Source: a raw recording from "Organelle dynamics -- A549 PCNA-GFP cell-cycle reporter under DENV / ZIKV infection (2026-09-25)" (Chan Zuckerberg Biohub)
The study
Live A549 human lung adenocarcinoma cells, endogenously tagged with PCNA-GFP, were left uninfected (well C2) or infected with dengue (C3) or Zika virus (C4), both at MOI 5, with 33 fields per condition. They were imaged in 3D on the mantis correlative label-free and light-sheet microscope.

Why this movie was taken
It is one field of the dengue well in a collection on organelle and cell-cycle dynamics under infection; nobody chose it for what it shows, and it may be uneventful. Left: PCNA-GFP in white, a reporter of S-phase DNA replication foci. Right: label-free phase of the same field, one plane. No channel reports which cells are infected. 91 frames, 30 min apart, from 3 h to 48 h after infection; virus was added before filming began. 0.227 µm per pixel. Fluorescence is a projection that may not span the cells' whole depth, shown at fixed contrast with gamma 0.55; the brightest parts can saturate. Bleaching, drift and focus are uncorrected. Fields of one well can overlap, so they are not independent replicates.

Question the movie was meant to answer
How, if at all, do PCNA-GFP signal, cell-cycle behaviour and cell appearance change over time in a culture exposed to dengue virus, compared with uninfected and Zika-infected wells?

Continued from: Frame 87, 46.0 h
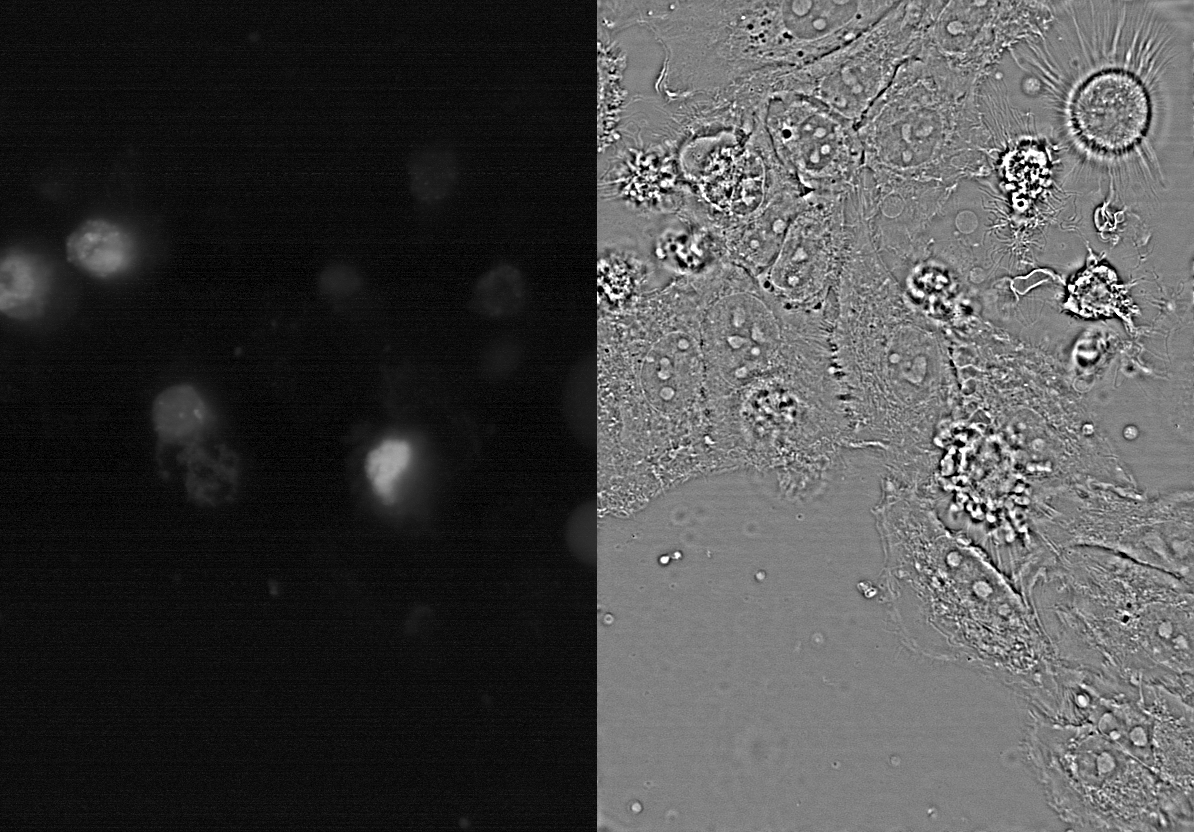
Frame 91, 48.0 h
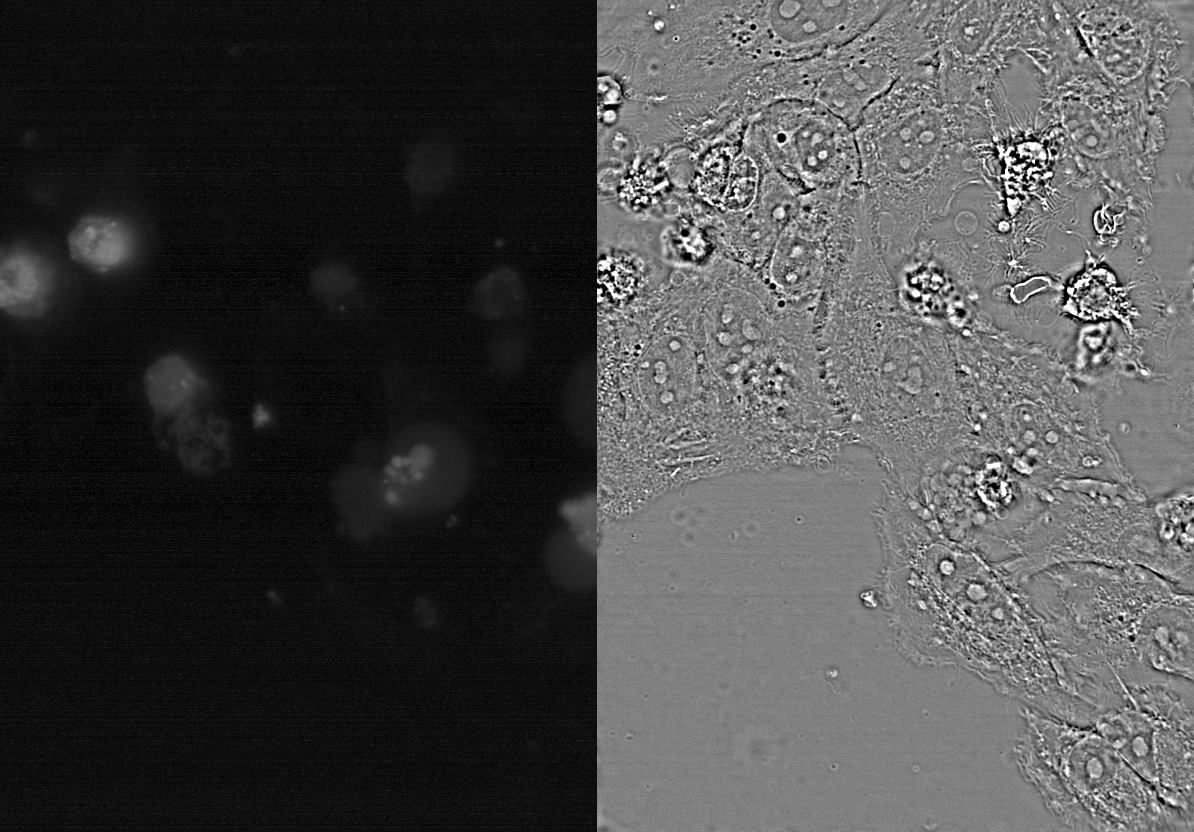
The last surviving PCNA-positive sister moves from apoptosis to probable secondary necrosis in about 1.5 hours, faster than the first sister did. By 46.5 h its compact nucleus has broken into bright PCNA-GFP lobes, most likely nuclear fragmentation, which favours death over mitosis. By 47 h its blebs have merged into a smooth body, and from 47.5 h dim bulges swell around the remaining clumps. Soluble PCNA has probably diluted or leaked as ion control failed, while some protein stays trapped in the fragments. At the sheet's right border another tagged cell's remains come into view, bright lobes beside a dim balloon by 48 h, so tagged-cell death is not limited to those followed.

Meanwhile the rounded dark cell near the upper right was indeed dividing: it splits into two blebbing bodies by 46.5 h and flattens by 47 h, leaving two spread cells with nuclei by 48 h.

Division and death thus coexist at 48 h. Of the four tagged daughters followed, none showed S phase and all have apparently died, but so few cells, without an infection marker, cannot attribute this to dengue.

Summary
These A549 cells form an adherent sheet in which PCNA loads onto DNA during S phase, then returns to a diffuse pool. At 3 h, three tagged cells were replicating. Their foci became fewer and larger, then cleared between about 7 and 8.5 h. The cells entered mitosis about 2 to 2.5 hours later: PCNA-GFP filled the cell as the nuclear envelope opened (metaphase at 11.5 h), then re-entered the daughters' nuclei by 12 to 14 h.

The four daughters in clear view showed no S-phase foci while alive. One collapsed at 18.5 h, another at 27 h, its probable sister by 28.5 h and the last at 46 h. Blebbing, compact nuclei and later ballooning suggest apoptosis followed by secondary necrosis. PCNA-dark cells also died, from about 19 h, yet others kept dividing: several between 5.5 and 12 h, a burst at 20.5 to 23 h, then at 26, 28.5, about 34.5 and 46.5 h. One apparently completed a full cycle of about 23 hours. Vacuoles swelled and cleared in at least four cells between 26 and 35 h. By 48 h dead remnants were scattered through a largely surviving sheet.

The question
The movie answers partly for changes over time. Replication and mitosis finished normally at first (3 to 14 h; metaphase at 11.5 h). Afterwards, tagged daughters kept even nuclear PCNA without foci (19.5 and 32.5 h), the longest-lived for about 34 hours, consistent with prolonged G1 or arrest. Deaths accumulated from 18.5 h, and PCNA-GFP ended up in fragmented or ballooned remnants (48 h). Dark cells still divided, so there was no field-wide block.

Other fields give only a rough comparison. In two of the three uninfected fields viewed, tagged daughters regained replication foci about 9 to 11 hours after mitosis, and one divided again near 46 h; all three sheets were nearly confluent at 48 h with few dead remnants. A second dengue field and one Zika field were gappy and strewn with remnants by 48 h, the Zika field earlier. Excess death is thus consistent with infection. The missing S phase is not general to the dengue well: two daughters in its other field showed foci within about 5 hours of division, but did not divide again and were lost to widespread death after about 40 h. With one well per condition, few tagged cells and no infection marker, neither effect can be assigned to dengue in individual cells.

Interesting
1. All four followed tagged daughters died without visible S phase, while uninfected tagged daughters re-entered it and many dark cells here survived. Infection, damage carried over from the mothers' S phase, or light stress on tagged cells could each contribute. The pattern is clear, but the sample is tiny and the cause unknown. Vary light dose in infected and mock cells, then stain for p21, γH2AX and viral antigen.

2. Large perinuclear vacuoles appeared and cleared within about two to five hours in at least four cells; one dark cell collapsed about 1.5 hours after clearing them, the tagged one about 15 hours after. One cell in the other dengue field did the same, whereas similar-looking bodies in uninfected cells persisted. They could be swollen ER or endosomes: ER-stress signalling is detected by 24 h in dengue-infected A549 cells (PMC2045667). Reversibility is well supported, but identity is not. Image ER and endosome markers with a dengue reporter and a fluid-uptake dye.

3. The lower pair's sisters died about 27 hours apart, despite sharing a mother and presumably similar exposure. Unequal viral load, stress signalling or inherited apoptotic proteins could explain this. The timing is certain, but the cause is speculative. Track many sister pairs with infection and caspase reporters, against mock cells.

